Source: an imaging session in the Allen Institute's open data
# One picture for minutes on end: gaze, repetition and walking reshape responses in deep visual cortex

Two neurons deep in a mouse's primary visual cortex lie almost silent while the same photograph flashes again and again. Then the eye jumps sideways by about five degrees. Both cells switch on and stay active for thirty seconds, until the eye jumps back. The picture on the screen has not changed.

This episode, the most striking of its kind in the session, could be seen because the mouse was impatient. Her task was to lick when the picture changed, and every premature lick postponed the change. She licked so often that single pictures repeated for up to three minutes. The session became an unplanned experiment on what moves cortical neurons when the stimulus stays the same. Repetition roughly halved their responses. Walking roughly doubled them. Small shifts of gaze turned some cells up and others down.

## The circuit and the experiment

Primary visual cortex receives the retinal image through the thalamus, and each of its neurons analyses a small patch of that image, its receptive field. The 83 excitatory cells recorded here, a few of which may be dendrites seen in cross-section, lay 375 micrometres below the surface. Other Allen Institute work assigns that depth to layer 5 (Millman and colleagues, 2020). That layer is a main output of the cortex, to other cortical areas and to the midbrain. The targets of these particular cells are unknown.

The cells made the calcium indicator GCaMP6f, which brightens when a neuron fires, and were imaged 31 times a second. Responses below are percentage rises in fluorescence. The surrounding mesh of axons and dendrites, the neuropil, gives a pooled measure of local activity, and its glow has been subtracted from the cells' signals. The neuropil began to brighten about 65 milliseconds after each picture appeared, as expected if stimulus and recording are correctly aligned.

The mouse, an adult female, was head-fixed on a running disc. For an hour, one of eight natural pictures flashed for 250 milliseconds, followed by 500 milliseconds of grey. An occasional flash was omitted. She had been trained on other pictures, and this was her third session with these. Five minutes of grey screen came before and after the task, and a 30-second film was shown ten times at the end.

She began a bout of licking about every 2.6 seconds, cutting short 1,280 of 1,344 trials. The picture changed only 57 times. The median series of identical flashes was 64 long, and the longest was 258. She caught 43 of 52 scored changes, but that flatters her. After a pause in licking of a little over two seconds, she licked at 80% of changes and also at 51% of plain repeats. The session therefore says much about seeing and little about deciding.

## A few cells speak at a time

Large calcium transients, rises of at least 15% that probably reflect bursts of spikes, were rare. The median cell produced 0.75 a minute during the task, and the eight busiest cells produced 37% of them all. A typical transient reached 28% and lasted 0.4 seconds at half height; about one in forty exceeded 100%. An average flash and its gap contained a transient in just 1.1 of the 83 cells.

Twenty-two cells were flash-driven, rising by at least 2% on average at the onset of some picture. Seventeen of them did so for only one of the eight. Even that picture evoked a large transient on only 6% of flashes in the median cell, although three dependable cells managed 47 to 67%. Over the whole cycle of flash and gap, 30 cells, including most of the flash-driven ones, clearly preferred one picture. These are the picture-preferring cells below.

Together the 83 cells identified the picture on 79% of single flashes from held-out series, where chance is 12.5%. Selective responses are expected in this task (Garrett and colleagues, 2020). They probably arise because a cell crosses threshold only when the right local pattern falls on its receptive field. If so, moving the eye should matter.

## A few degrees of gaze change which cells respond

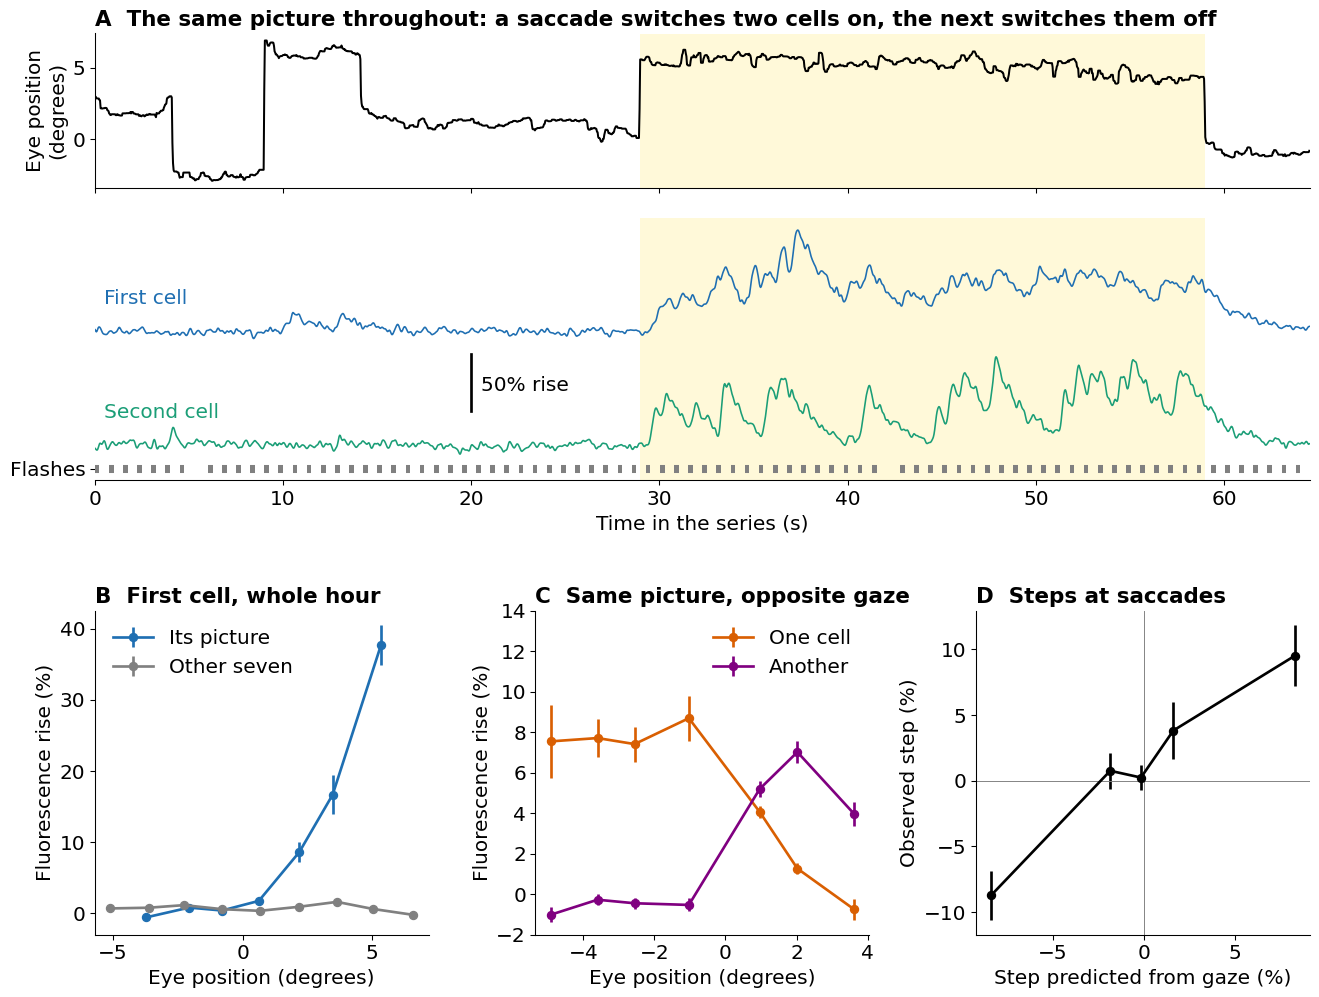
The eye made 164 saccades, or rapid jumps, during the task. They measured about 5 degrees and came a median of 10 seconds apart. That size rests on an assumed camera calibration, but it is close to the 6.65 degrees found in a large survey of head-fixed mice (King and colleagues, 2023). Nearly all horizontal eye positions lay within a span of 10 degrees.

For some cells that span was the difference between silence and strong activity. The first cell in the figure averaged 25.5% when its picture was showing and the eye was more than 3 degrees to one side. With the same picture and the eye elsewhere, it averaged 2.0%. With the favoured eye position and the other seven pictures, it averaged 1.4%. Strong activity needed both (panel B). Two cells that shared another picture favoured opposite eye positions (panel C), which a general rise in excitability could not produce.

Within single series, activity varied with horizontal eye position in 18 of the 30 picture-preferring cells. In about a third of the 30, the relation was stable enough to predict activity in held-out series. In those cells it explained a median of 14% of the variance from flash to flash, and at most 32%. Across 66 saccades made in mid-series, activity stepped 1.6 times as far as it did over equal stretches with a steady eye. Steps went up as often as down, and they followed each cell's gaze preference in other series (rank correlation 0.44; panel D).

Arousal and movement do not account for this. Within series, gaze still mattered in 16 cells after allowing for pupil size, running, licking, repetition and displacement of the brain. The held-out prediction weakened, to 8% of variance, on the half of the flashes that were free of licks. The neuropil around most of these cells did not share it.

The likely mechanism is simple: a saccade slides the picture across the retina and brings a different edge into each receptive field. A pure eye-position signal should look the same whatever the picture, and this one did not. The population's activity tracked gaze with a correlation of 0.59 when read with a rule learned on the same picture, and only 0.24 with a rule learned on the other pictures. The surprise is the sharpness, since mouse receptive fields are commonly ten degrees wide or more. A firing threshold could turn a modest change of input into an almost all-or-none output.

Gaze is far from the whole explanation. In the median picture-preferring cell it predicted almost nothing from one series to another. The first cell met its favoured combination in four series and stayed silent in the last; over half of those flashes came from the series in panel A. Even there, an earlier five-second glance to a similar position roused the two cells only weakly.

## Some cells report a picture after it has gone

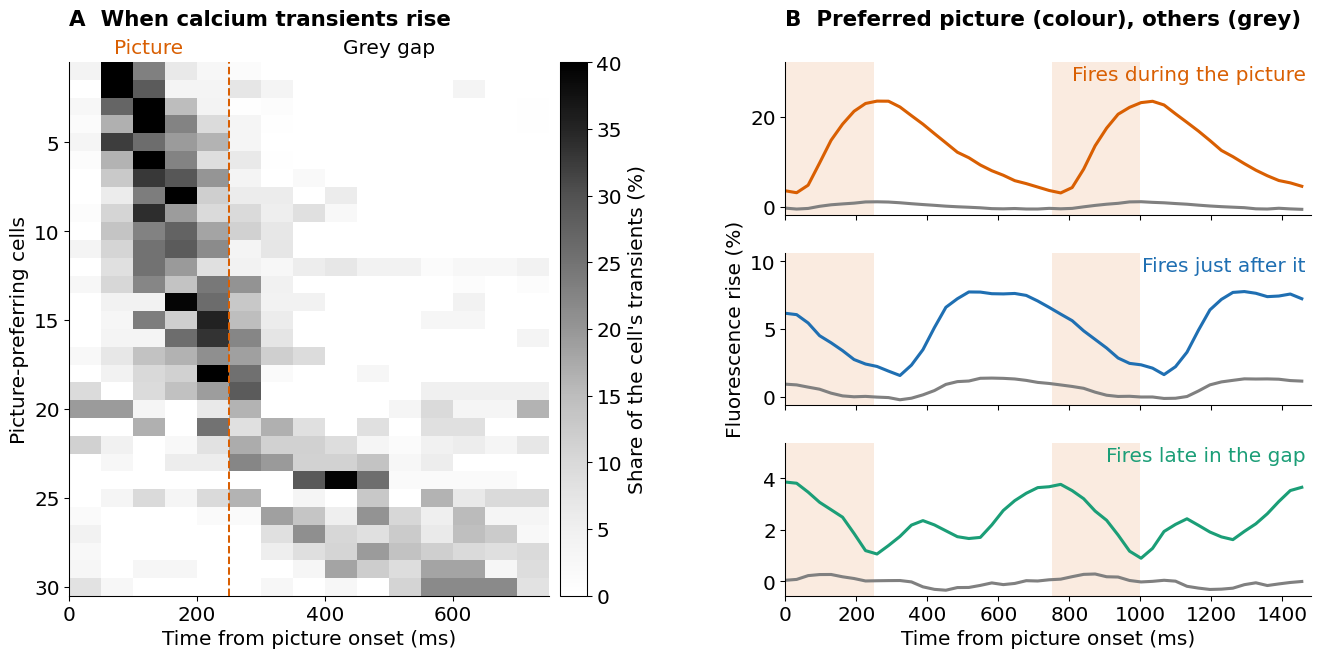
The picture-preferring cells divided the flash cycle among themselves. Eighteen fired with the picture. Of their transients, 95% rose between 50 and 330 milliseconds after its onset, a window covering 37% of the cycle. Each had its own typical moment, from about 100 to 220 milliseconds.

Six cells avoided that window, placing only 13 of their 336 transients in it. They fired 430 to 600 milliseconds after onset, when the screen had been grey for roughly 180 to 350 milliseconds. These were fresh rises in calcium, so they cannot be the slow decay of an earlier response, and the pattern held away from licks. The remaining six cells, including the pair switched on by the saccade, had intermediate or loose timing.

Averaged around the flash, a gap cell looks suppressed by its picture. Yet four of the six needed the flashes in order to fire. They produced 3.6 to 10.7 transients a minute while their preferred picture was repeating, and no more than 0.3 a minute on a continuously grey screen. Each answered strongly to between one and three of the eight pictures. The other two were also active on plain grey, and for them the flash may simply interrupt ongoing firing.

The four selective cells may rebound from inhibition evoked by particular pictures. Alternatively, the return to grey may be their real stimulus, since a dark patch that vanishes is a local brightening. The recording cannot separate these. Either way, the circuit carries new activity about the last picture well into the blank interval. That could help a comparison with the next picture, but such a use is a guess.

Omitted flashes drew little response. Only four of the 83 cells rose significantly, by about 3% late in the lengthened gap. Electrical recordings in this task likewise find a gradual ramp in visual cortex, with no distinct response to the missing picture (Nitzan and Buzsáki, 2025).

## A hundred repeats halve the response but leave most of the message

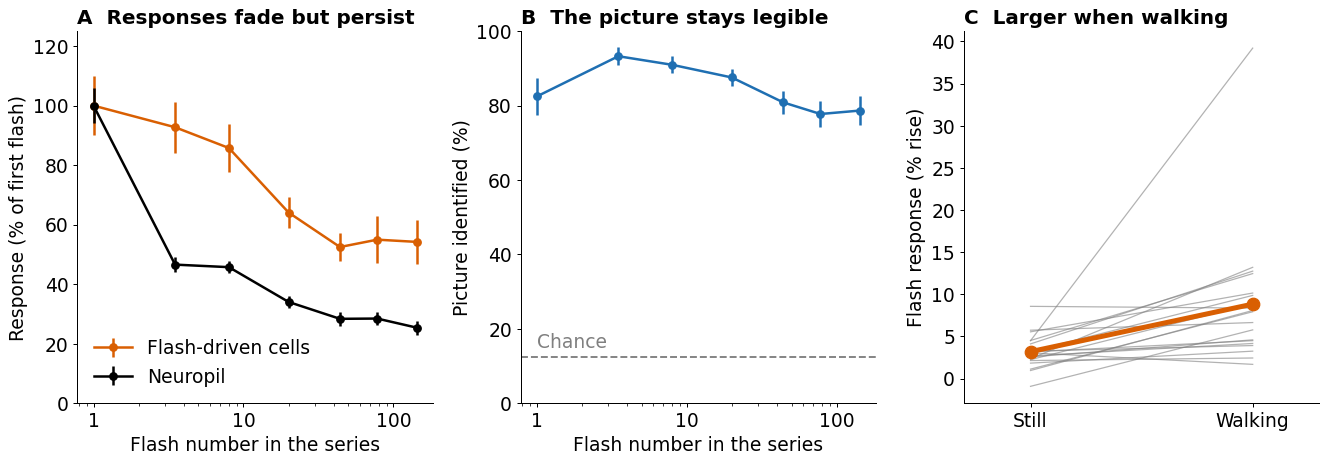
The neuropil and the flash-driven cells adapted at different speeds. The neuropil rose by 4.6% on the first flash of a new picture, 2.1% on the next four, and 1.2% beyond the hundredth. Its large first response remained when the mouse did not lick promptly. The flash-driven cells began at 8.9% and were still near 8% over the next four flashes. They fell to 5.7% over flashes 11 to 30, and to 4.8% beyond the hundredth.

The fading was essentially over within a minute. In the 19 longest series, the early part of the cells' response shrank by about a third after flashes 11 to 30, but it was no smaller beyond the hundredth flash than over flashes 61 to 100. The pupil was wider just after a rewarded change, but the decline survived allowance for pupil size and running.

The picture stayed legible. Beyond the hundredth flash the population still identified it 79% of the time in the average series (70% of all such flashes), against about 90% over flashes 2 to 10 (panel B). A new picture thus seems to evoke a broad surge that collapses at once, together with a selective response that wears down over tens of seconds and then persists.

Depression of heavily used synapses and a slow build-up of inhibition are plausible causes; neither was measured. Part of the contrast between cells and neuropil is selection. Cells picked for their response to first flashes faded faster, and a cell that answered only those would hardly count as flash-driven in a session made almost entirely of repeats.

One skipped flash brought no clear recovery. The cells reached no higher a level after an omission than before it, and their rise looked larger mainly because calcium from the previous flash had had longer to clear. The mouse did notice the break in rhythm. When she had paused in her licking, she licked at 31 of 39 flashes that followed an omission, as readily as at true changes.

## Walking gives back part of what repetition takes away

The mouse mostly sat or shuffled during the task, exceeding 5 centimetres a second on only 12% of flashes. Those moments mattered. Within the same series, and after at least ten repeats, flash-driven cells responded to their picture with 3.2% when she was still and about 7% when she walked. One extreme series, left out of that value, lifts the walking mean in panel C above to 8.8%. The increase appeared in 17 of the 19 series that allowed the comparison. It made up about half of what had been lost since the first flash of those series.

The gain was selective. Cells that preferred other pictures barely moved, from 0.5% to 0.6%, which argues against a general brightening of the tissue. The pupil widened during walking, and about a third of the gain could be put down to that arousal. Arousal without walking also helped. When the mouse was still and not licking, a pupil about 10% wider went with responses of 3.5% instead of 1.9%.

Locomotion is known to amplify visual responses. A common explanation is release from inhibition, although direct recordings of inhibitory cells show that this account is incomplete (Pakan and colleagues, 2016). What this session adds is that the amplification is still available deep into a monotonous series, which argues against simple exhaustion of the cells.

Saccades gave a briefer lift. When one fell within 250 milliseconds before a flash, the median response doubled, from 4.0% to 8.1%, and was back to its old size on the next flash. Earlier saccades gave no clear lift. This rests on 44 events and a time window chosen after seeing the data. It suggests a passing boost in excitability, with no lasting reset of adaptation.

## A film wakes silent cells and silences a busy one

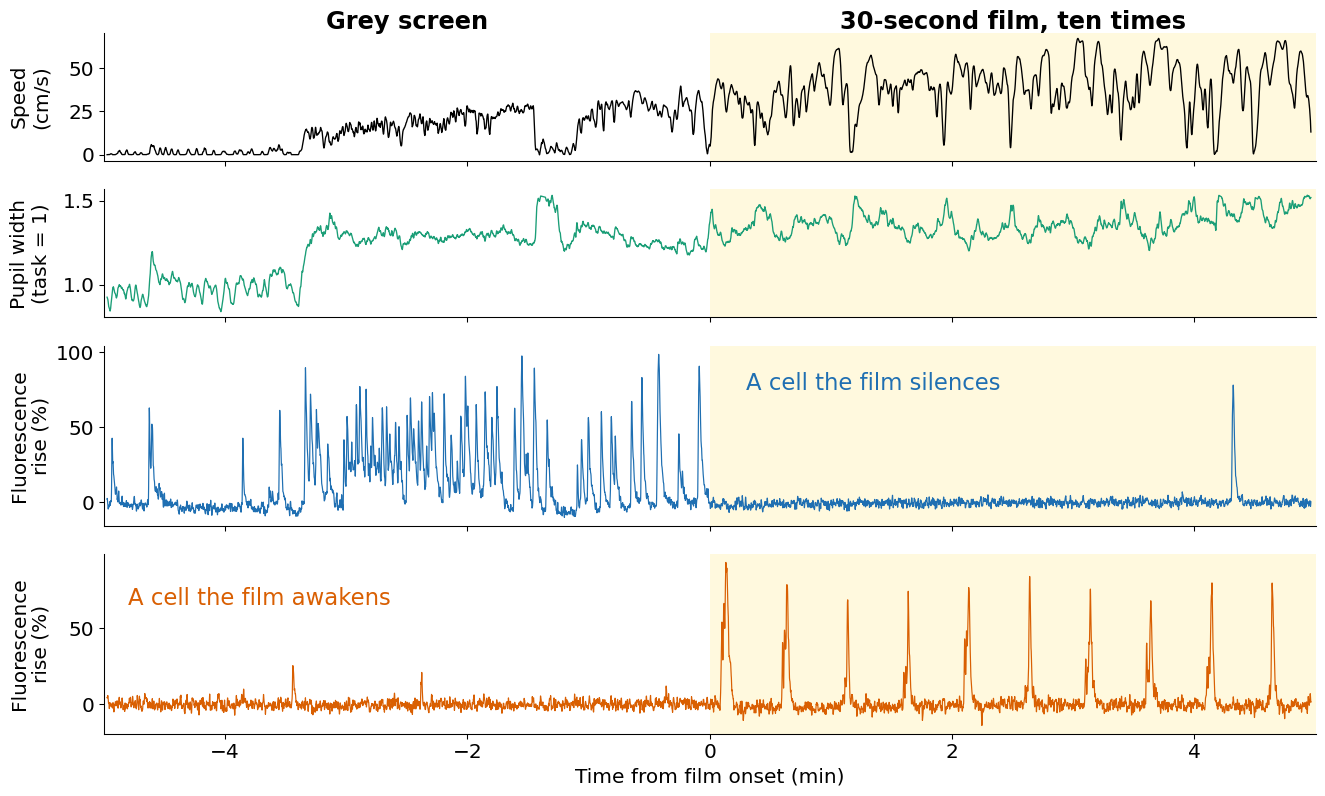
Many cells that had little to say about the eight pictures were capable of vigorous responses. The film evoked large, repeatable responses in 33 cells, about half of which were neither flash-driven nor picture-preferring. One had produced five transients in the whole task hour. It fired on all ten showings of the film, always peaking within the same half second. Across cells, the strength of the picture response did not predict the reliability of the film response (rank correlation 0.06).

The film presumably offered features, including motion, that eight still pictures lacked. But the mouse was also running at an average of 39 centimetres a second, with her pupil 36% wider than in the task. Stimulus and state cannot be separated as causes of this recruitment.

For a cell that the film silenced, they can largely be separated. During the task it behaved like a running detector, producing 2 transients a minute at rest and 17 at speeds of 10 to 30 centimetres a second. On the grey screen it produced 18 a minute at those speeds. When the film began it stopped, and fired once in five minutes. In the 57 seconds of film spent at matching speeds, about 17 transients would be expected, and there were none. Its rate had been falling before the film, to about 12 a minute, so a slow decline may contribute. A second cell went from 18 transients on the grey screen to none in the film.

The running cell was also one of the two gap cells that were active on plain grey. It resembles the suppressed-by-contrast neurons that make up a few percent of cells in visual pathways (discussed by Millman and colleagues, 2020). A plausible circuit is excitation linked to running, vetoed by inhibition whenever there is a pattern to see. Flashed pictures would leave gaps in that inhibition, and a continuous film would leave none.

## An apparent licking signal is probably tissue movement

Even on a blank screen, 29 cells brightened around each lick, and the neuropil peaked at 3.0%, as high as for an ordinary flash. The rise began before the tongue touched the spout, so it could easily pass for a motor command reaching visual cortex.

But each lick also displaced the brain by roughly 5 micrometres. Displacement and brightening had nearly the same quarter-second time course, aligned to within one imaging frame. The size of the brightening followed sideways displacement only loosely from lick to lick (correlation 0.24), and movement in depth was not measured, so a neural contribution remains possible. These cells give no secure evidence of coding for licks.

## What to take from one mouse

These results come from one plane in one animal on one day. They cannot show what is special to layer 5, or what growing familiarity with the pictures did to the responses. The indicator misses many single spikes, so the circuit is less silent than it looks.

Within those limits, a cell's response to its picture proved to be conditional. It depended on the moment in the flash cycle, on how long the picture had been repeating, on whether the mouse was walking and, for a third to over half of the picture-preferring cells, on where the eye was pointing. Any area that reads this population to detect a change in the world must discount the changes that the animal causes itself.

